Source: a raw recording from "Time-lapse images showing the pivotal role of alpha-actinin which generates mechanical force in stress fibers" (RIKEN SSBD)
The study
The authors use mouse C2C12 myoblasts expressing either an shRNA against all four isoforms of the actin crosslinker alpha-actinin (a knockdown, not a knockout) or a non-targeting control shRNA. The collection holds confocal time-lapse and FRAP recordings of stress fibers, and 4-hour migration movies of sparse cells on glass or 2.3 kPa polyacrylamide gel.

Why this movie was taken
It is one of several control recordings for the single-cell migration assay, to be compared with knockdown cells. Live cells with the non-targeting shRNA were seeded sparsely on fibronectin-coated glass and grown overnight. Grey is phase contrast (Nikon BioStation IM, 37 °C, 5% CO2); there is no fluorescent marker. Single panel, 25 frames, 10 min apart, 0 to 240 min; 0.441 µm per pixel, field 353 x 265 µm. No stimulus or drug is recorded. Each frame is one plane chosen for sharpness from seven 2 µm apart; the chosen plane changes at frame 12 (110 min), so a step in focus or halo there comes from processing. Contrast is fixed, bright halos can clip, and drift and background are uncorrected. Whole-field brightness changes are probably instrumental, and stationary blurred rings or shading probably optical or out-of-focus material (both inferred).

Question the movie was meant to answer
How do control myoblasts on glass behave over four hours, in position, shape and edges, if they change at all?

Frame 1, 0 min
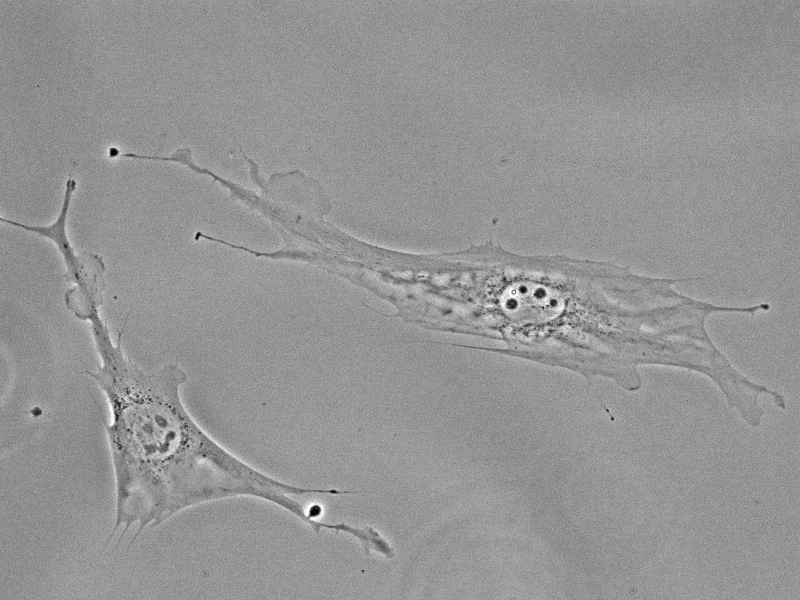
Two control C2C12 myoblasts sit apart on fibronectin-coated glass, both well spread and gripping the substrate at several ends, with no direction of travel readable yet. In such cells, actin polymerization pushes out thin lamellipodia, integrin adhesions anchor them to fibronectin, and myosin II pulling on stress fibers tensions the body and eventually frees the rear. Alpha-actinin crosslinks these fibers and is expected to be present here, since the shRNA is non-targeting; the movie gives the baseline migration and edge behavior against which knockdown cells are judged.

One cell is a long spindle of roughly 300 µm including its processes, and faint lengthwise streaks in its body are probably stress fibers, though phase contrast cannot identify them. The other is triangular, and its smooth inward-curving edges between anchored corners suggest contractile tension. Both carry small thin ruffle-like sheets along their arms, likely sites of protrusion, while thin strands ending in dark knobs look like retraction remnants of earlier contact. Each nucleus is intact with dense nucleoli, so both cells appear to be in interphase, and dark granules around it are probably lysosomes, lipid droplets or other organelles. Whether any edge is advancing or withdrawing needs later frames.

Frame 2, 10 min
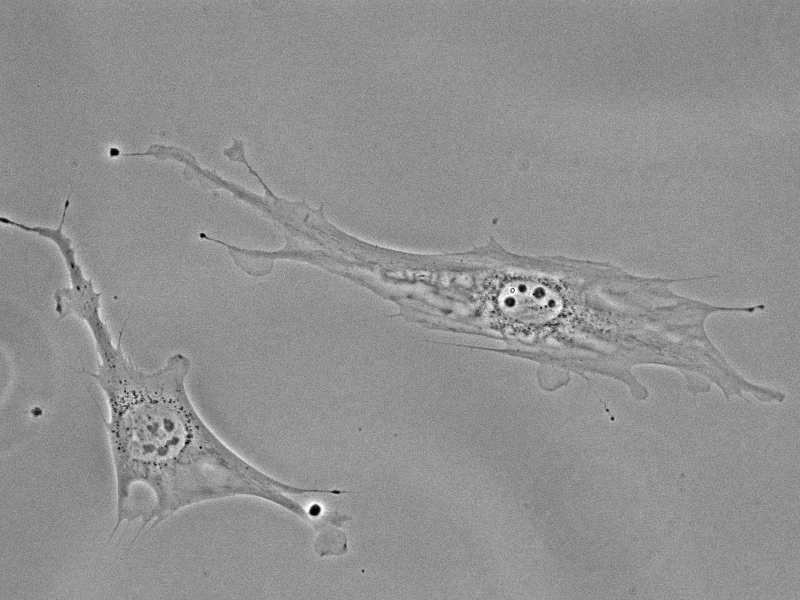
Both myoblasts keep remodelling their edges while their bodies stay almost in place, so protrusion and retraction are local and have not yet combined into travel. In the spindle cell, the broad ruffle on the upper left arm has withdrawn, leaving a thin stalk with a small fan. New rounded sheets have spread beneath the lower left arm and along the lower flank near the nucleus, while the sheet at the opposite end has narrowed to a pointed tail. Turnover within 10 min fits Rac-driven actin bursts, probably Arp2/3-dependent, that collapse where adhesions fail to mature.

The triangular cell has lost about 20 µm from the far end of its lower right arm, where small thin sheets now fan out near the tip; its upper arm has also thinned at one branch. Its concave sides hold their shape, suggesting sustained tension between firm anchors. An arched boundary has sharpened near its base, either local thinning or a retreating edge.

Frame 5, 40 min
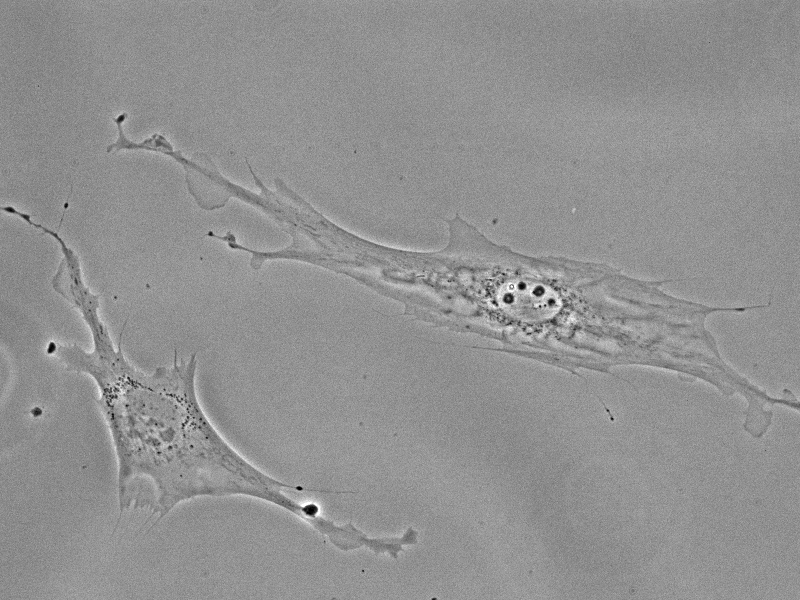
The triangular myoblast is extending one protrusion on its lower right arm while sheets elsewhere rise and fail. At 20 min this tip was split into a fan and a dark-tipped stalk; the stalk was absorbed while its sibling fan spread and lengthened, carrying the tip roughly 31 µm beyond its 10 min position and reversing the loss noted earlier. Newly formed adhesions probably hold this sheet long enough for actin growth to continue.

The corner lobe beside the nucleus ballooned, then collapsed to spikes, and a new left-side lobe narrowed behind a dark tip. The arched boundary near the base stays fixed, which argues against a retreating edge there. Dark granules gather above the nucleus, whose rim fades; nucleoli remain, so flattening or a height change is likelier than mitosis.

The spindle cell lost its lower-flank lobes, raised a sheet on the opposite flank that sharpened to a point, and extended its right tail out of view. Its nucleus has moved only 1-2 µm, and that of the triangular cell about 4 µm.

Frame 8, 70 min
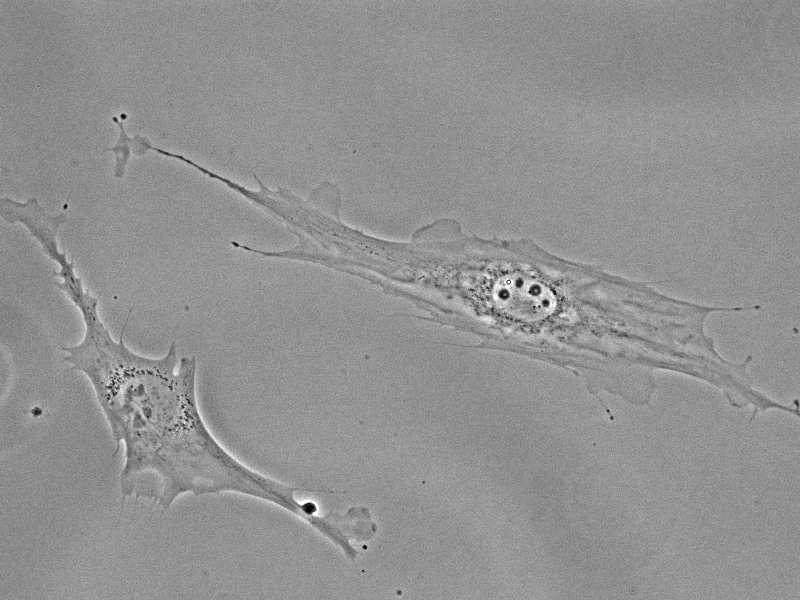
The triangular myoblast shifts its main effort from the lower right arm to the upper arm, and its nucleus follows. The lower arm tip has shortened by about 20 µm since 40 min, despite still raising small fans, suggesting its adhesions failed to hold. The upper arm, a beaded strand at 40 min, filled with a sheet by 50 min, narrowed to a spiky shaft, then spread a new fan at its far end. The nuclear region has moved roughly 9 µm toward that arm and its nucleoli about 14 µm, so the nucleus probably turned as it moved. The lower left flank notched inward, leaving a thin spike; together these could be early repolarization.

The spindle cell keeps its nucleus nearly in place. Its upper left arm has drawn into a thin thread whose small fan still grips, and its lower left arm has pulled back about 10 µm, probably by actomyosin contraction. Short-lived sheets appear and collapse along its upper flank, and another has just opened below, so protrusion remains unpolarized.

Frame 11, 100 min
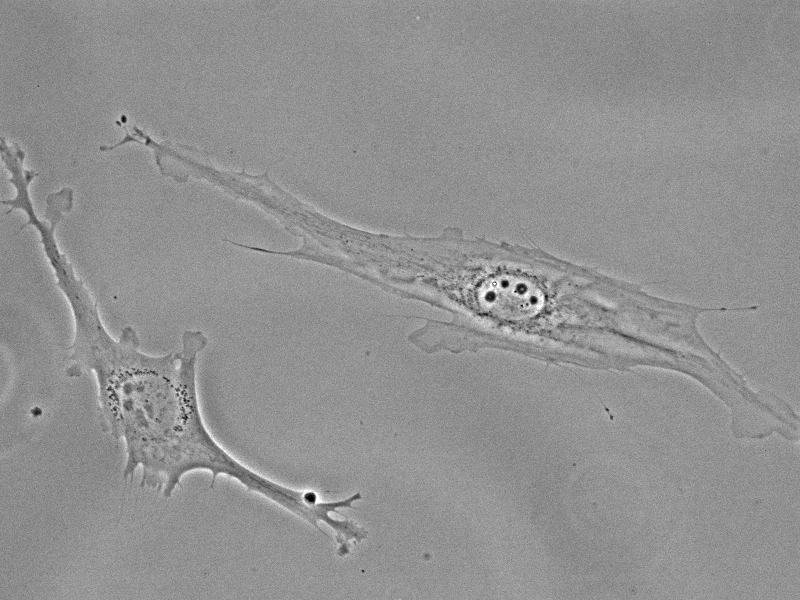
The triangular myoblast now protrudes farthest on its upper arm, while its base and lower arm give way. The upper arm's fan narrowed by 80 min, respread by 90, and now reaches about 25 µm beyond its earlier visible extent, though the field edge may hide part of it. Smaller lobes have also opened on both flanks beside the nucleus, so protrusion is not confined to one end. Meanwhile the basal edge next to the lower arm pulled into concave arcs between spikes, retreating up to about 8 µm. The lower arm's fan split into narrow prongs, consistent with contraction against remaining adhesions. Its nucleus hardly translates; the regrouped nucleoli suggest rotation.

The spindle cell's nucleus shifted by about 6 µm toward its left arms, mostly before 90 min, while the upper arm's thread was refilled by successive sheets. That may be early polarization, but sheets also alternate sides on the opposite tail and one opened beneath the nucleus, so its ends still compete.

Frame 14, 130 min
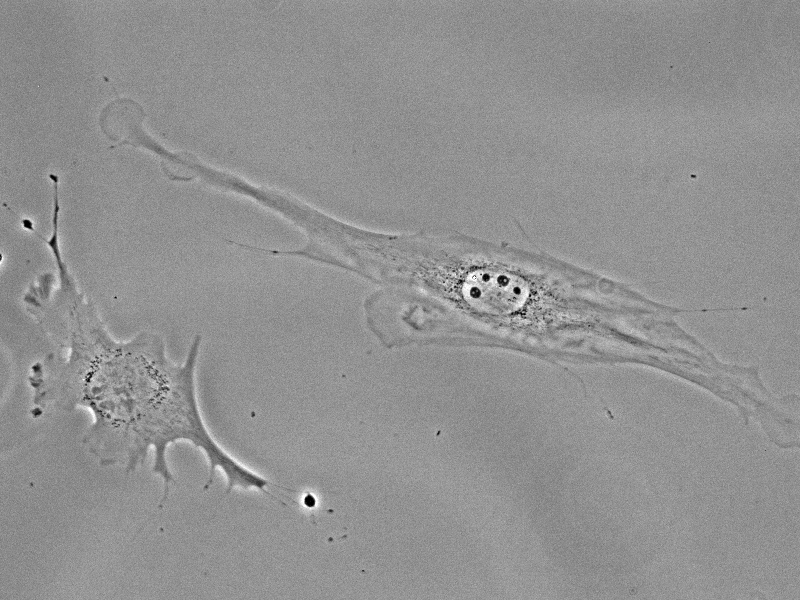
The triangular myoblast withdraws both long arms and protrudes sideways from its left flank instead, carrying its nucleus with it. The upper arm branched into dark-knobbed tips by 110 min, then thinned to forked threads. Small flank lobes spread from 120 min into ruffled sheets reaching up to about 30 µm beyond the old flank, in two patches with a notch between, while thinner sheets opened under the base. The lower right arm shortened by roughly 45 µm, mostly after 110 min, leaving fine retraction fibers; the round dark body beside it stayed put, so it was not part of the arm. The nucleus and granules shifted about 12 µm toward the left flank. Probably adhesions under the flank sheets hold while myosin contraction peels off the rear, deepening the arcs between basal anchors.

The nucleoli, sharp at 110 min, have paled into irregular patches inside the granule ring. This may be chromatin condensing at mitotic entry, so the loss of the arms could be the start of mitotic retraction and not a turn in migration.

The spindle cell's nucleus drifted another 8 µm or so leftward. Its left tip rounded into a smooth fan and the sheet beneath its body widened and ruffled, but a fan also reopened on its right tail, so polarity remains incomplete.

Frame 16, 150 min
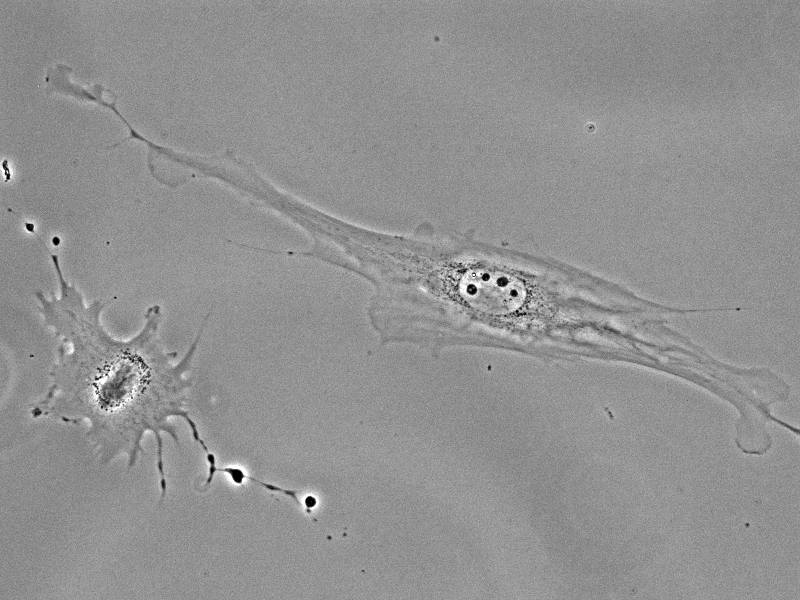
The triangular myoblast is probably entering mitosis: it is pulling in its edges while a mitotic figure forms. The granule ring tightened from about 36 to 26 µm across, and the patchy dark clumps inside it at 130 min, plausibly condensing chromosomes, gathered by 150 min into one elongated dark mass within a clear zone. That fits chromosomes congressing on a spindle that excludes organelles (prometaphase or early metaphase), though phase contrast cannot show the spindle. The left sheets drew back toward spikes, and the lower arm drained by 140 min into a beaded strand still tethered to the glass. In other cells, CDK1-cyclin B1 dismantles focal adhesions at mitotic entry (PMC9106588) while Rho-driven cortical tension rounds the body.

The spindle cell stays in interphase and its nucleus nearly stalls. Its left tip advances about 30 µm beyond a thinning neck, while its right tail narrows to a dark thread with new lobes at the root, so polarity remains unresolved.

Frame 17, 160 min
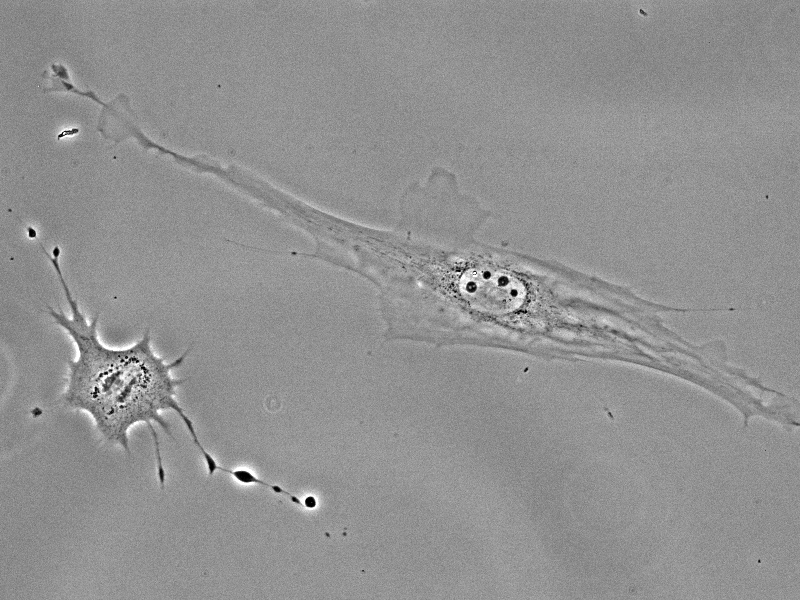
The triangular myoblast is still in early mitosis, probably prometaphase: the dark mass of 150 min now appears as two roughly parallel bars, each about 11-12 µm long and 7-8 µm apart, ringed by dark granules. They may be chromosomes around a forming spindle, such as the two sides of a chromosome ring seen from above. Early anaphase could give a similar picture, but the cell has not rounded and shows no furrow, and phase contrast cannot show the spindle.

The cell body has contracted into a compact polygon with deep, bright-rimmed arcs, as expected if cortical tension thickens it. Its left edge has let go of the spot beside a debris particle that lay on the glass before the cell reached it. Long threads still tether the upper and lower ends; such retraction fibers can orient spindles in other cells.

The spindle cell's nucleus stays put while a new lamellipodium, about 45 µm wide, spreads from its upper flank. Its left tip fan shrivels to dark knobs and its right tail lobes collapse, so protrusion has switched sites without establishing a front.

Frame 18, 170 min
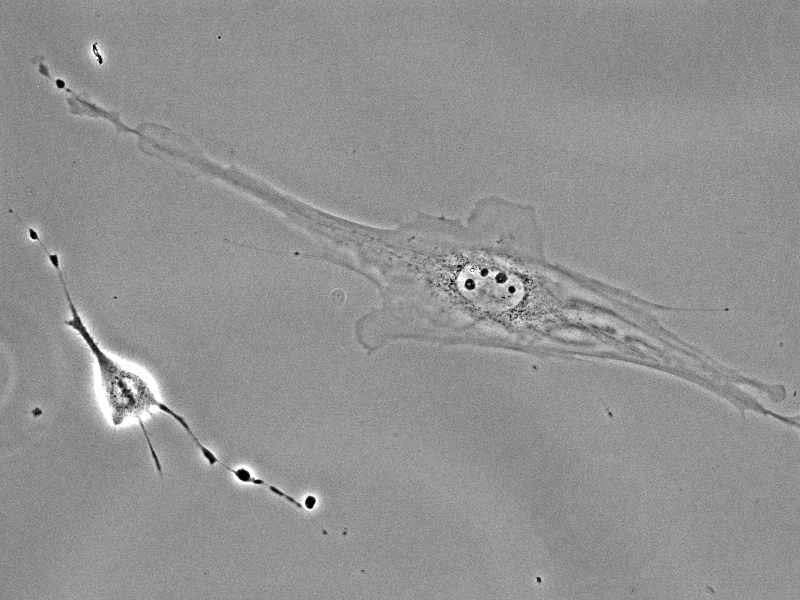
The triangular myoblast is now rounding up strongly, and its chromosomes appear as one dark, uneven bar about 14 µm long in a clear zone, consistent with a metaphase plate. The two bars of 160 min have probably congressed into this one, although overlapping sets seen from another angle cannot be excluded. The body has shrunk from roughly 47 to 26-30 µm across, lost most of its spikes and gained an intense phase halo, so it is thicker. Cortical actomyosin tension and osmotic pressure drive such rounding in other cells. Threads still anchor both ends, and the bar runs roughly along their line, so a spindle at right angles to it would point across the tethers and not along them.

The spindle cell's nucleus stays put. Its upper-flank lamellipodium has partly collapsed and regrown nearer the right tail, while a lower-left lobe advances about 12 µm and the right tail narrows beside a blunt lobe. Protrusion remains unpolarized.

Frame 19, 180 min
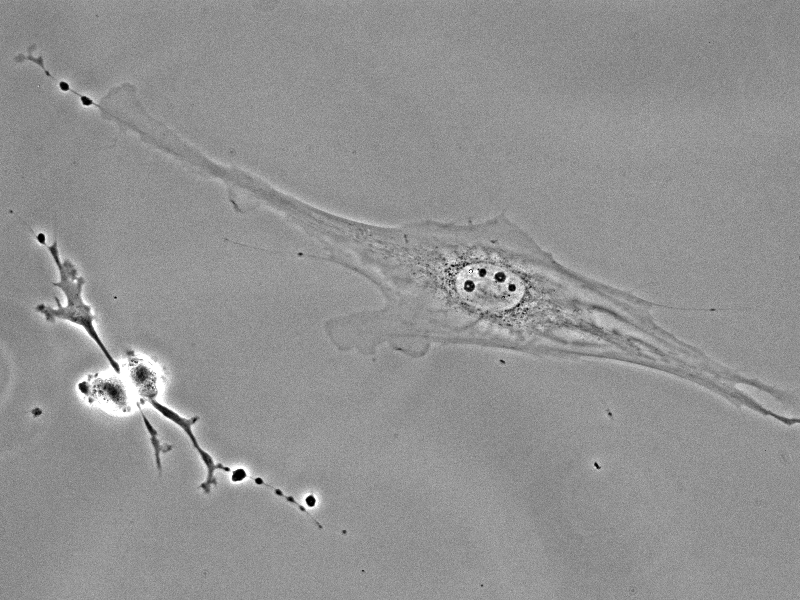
The triangular myoblast has passed through anaphase and is now in cytokinesis: two rounded bodies, each with its own dark chromatin mass, lie on either side of a deep furrow. The masses are about 15 µm apart, across the 170 min bar, which supports the metaphase reading. In other cells, anaphase spindle signals activate RhoA at the equator, and an actomyosin ring constricts there. The halo hides any midbody, so abscission cannot be judged.

The furrow lies roughly along the line of the tethers, so the cell divided across its retraction fibers rather than along them. Dark knobs on the daughters' outer margins are probably blebs that release cortical pressure. Both main arms have already thickened and sprouted branched sheets, suggesting adhesion and protrusion are resuming as Cdk1 activity falls, though cytoplasm squeezed out by contraction could contribute.

The spindle cell's nucleus stays put. Its upper-flank sheet has collapsed to a point, while its lower-left lobe advances roughly 15 µm and its upper-left arm sheet about 20 µm.

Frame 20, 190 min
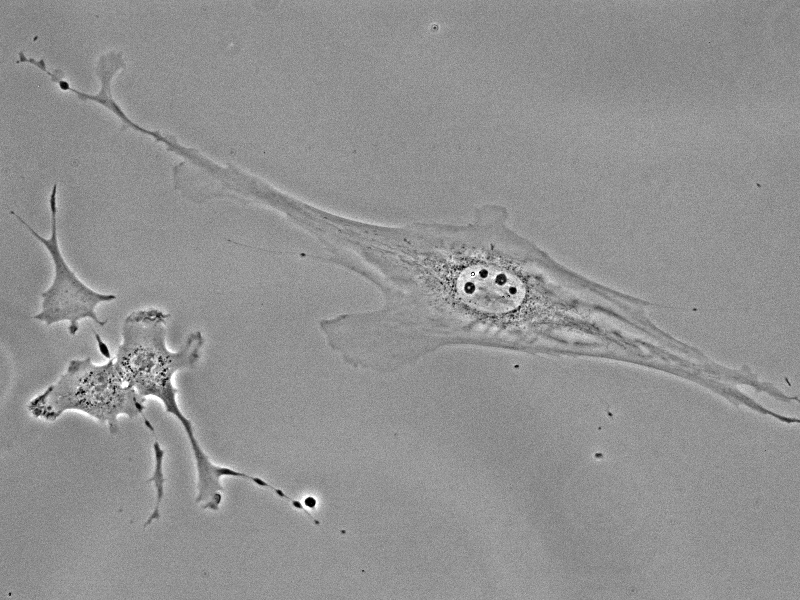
The daughters have left the rounded state and are respreading on fibronectin. Their halos have mostly vanished as they flattened, and ruffled sheets now extend about 25 µm from the left daughter, over a debris particle lying on the glass there, and about 20 µm upward from the right one. In other cells, falling Cdk1 activity lets integrin adhesions rebuild and Rac-driven actin restart. The compact chromatin masses have given way to paler, granule-ringed areas roughly 26 µm apart, consistent with decondensing chromatin in re-forming nuclei. A bright spot between the daughters may be the intercellular bridge; abscission cannot be judged.

The right daughter keeps the lower arm, whose end has broadened. The upper arm has spread into a sheet about 36 µm wide, but its stalk has thinned to a bead and perhaps a thread, so neither daughter may recover it. Protrusion there probably needs no adjacent nucleus.

The spindle cell's nucleus stays put while its lower-left lobe broadens and its upper-left arm sheet narrows to a stalked fan.

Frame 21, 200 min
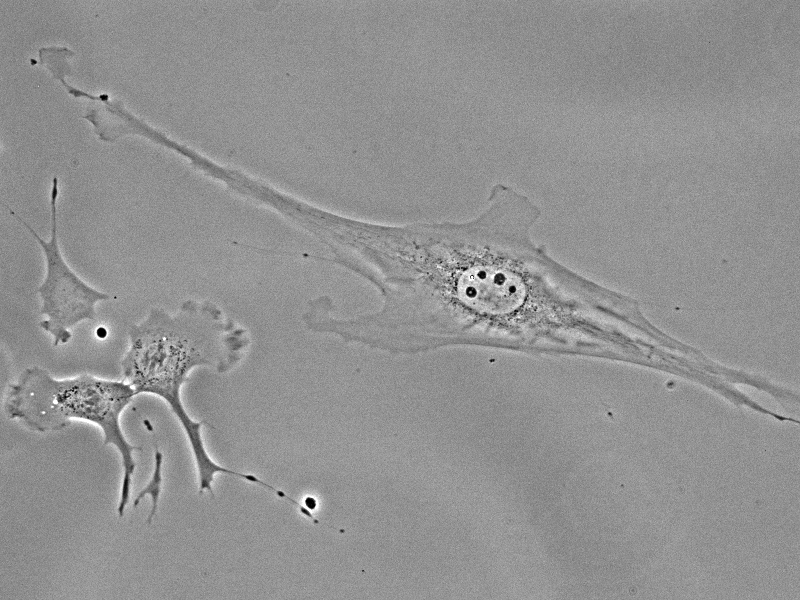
The daughters are establishing opposing fronts and pulling apart. Their granule-ringed nuclear regions are now about 39 µm apart, up from about 26 µm, and each daughter has replaced small ruffles with a broad lamellipodium on the side away from its sister. Post-mitotic adhesion and Rac-driven actin growth probably supply this traction. A narrow bright junction still appears to join them, so abscission is unproven. Bright vesicles behind the left front may be macropinosomes, and the debris particle it overran is no longer in place, probably swept rearward with the cell surface. That daughter also grew a new arm roughly 40 µm long beside the old beaded strand, perhaps along a retraction fiber left by the parent's base, while the right daughter's arm shortened by about 8 µm.

The parent's upper arm now looks severed: its stalk bead has rounded into an isolated dark sphere. The fragment still raises ruffles, supporting the idea that protrusion needs no nucleus.

The spindle cell's nucleus stays put. Its upper-flank sheet regrows by about 10 µm as the lower-left lobe narrows, and its left arm loses the stalked fan while sheets open nearby, so it remains unpolarized.

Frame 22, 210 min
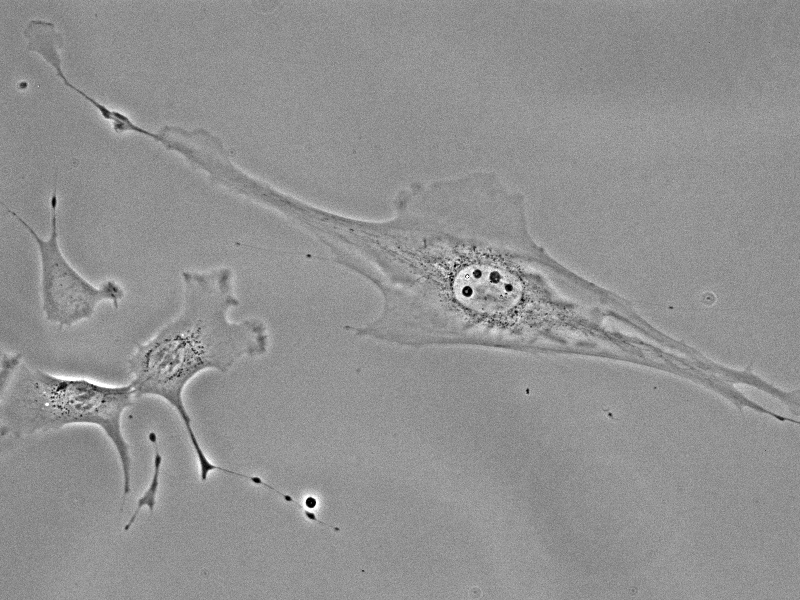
The daughters keep migrating apart, and both contribute: their granule clouds separate by roughly another 13 µm, the left one shifting about 9 µm and the right one about 6. In the left daughter the granules now crowd the front side of a paler, streaked nucleus, so organelles are probably being placed ahead of it; in migrating myoblasts the Golgi and centrosomes likewise turn toward the leading edge (PMC7593626). The right daughter's front has split into two ruffled lobes with a concave notch between, the upper one advancing about 14 µm, probably where local actin growth outpaces edge retraction. The left daughter's front runs out of view, and fewer bright vesicles remain, consistent with macropinosomes shrinking. Both trailing arms shorten by about 5-10 µm, probably through contraction. A narrow junction persists, so abscission is still unproven.

The severed arm fragment stays spread and ruffles at a new corner, although its upper spike withdraws; the dark sphere beside it is gone, probably detached.

The spindle cell's nucleus hardly moves. Its upper-flank lamellipodium nearly doubles in width to about 55 µm while its lower-left lobe retracts about 18 µm to a spike. Its left arm's sheet collapses into a dark knot, yet the distal fan still advances about 10 µm, so polarity remains unsettled.

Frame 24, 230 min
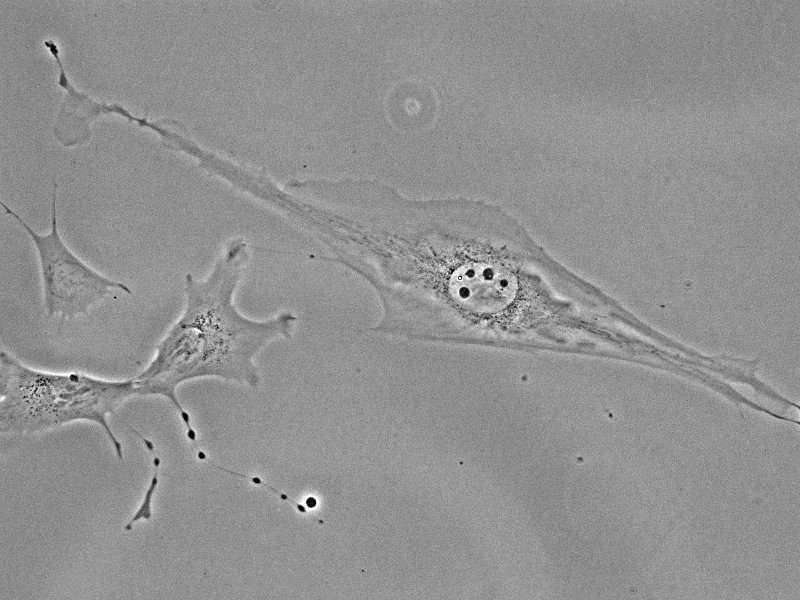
The daughters' separation is now drawing on their trailing ends. Their granule clouds move another 20 µm or so apart, at a steady 10 µm per interval, and in both cells the granules now lie mainly ahead of a paler, streaked nucleus that moves less. Each daughter has thus arranged its organelles toward its own front. The right daughter's front has narrowed from broad ruffled lobes into three pointed corners with concave edges between them, the upper two about 15 µm farther out, suggesting myosin tension between newly anchored tips. Behind it, the trailing arm drains into a string of dark beads, probably membrane pearling as cytoplasm and actin withdraw; the left daughter's arm shortens by about 18 µm. The junction stretches into a narrow neck with a bright spot, so abscission remains unproven.

The severed fragment is still spread, exchanging its ruffled corner for a thin spike.

In the spindle cell, the flank lamellipodium spreads along the left arm to roughly 110 µm wide while its original crest retreats by about 12 µm. The left tip fan shrivels as a new lobe opens below it, and the nucleus shifts only 2-3 µm, so these protrusions still produce little travel.

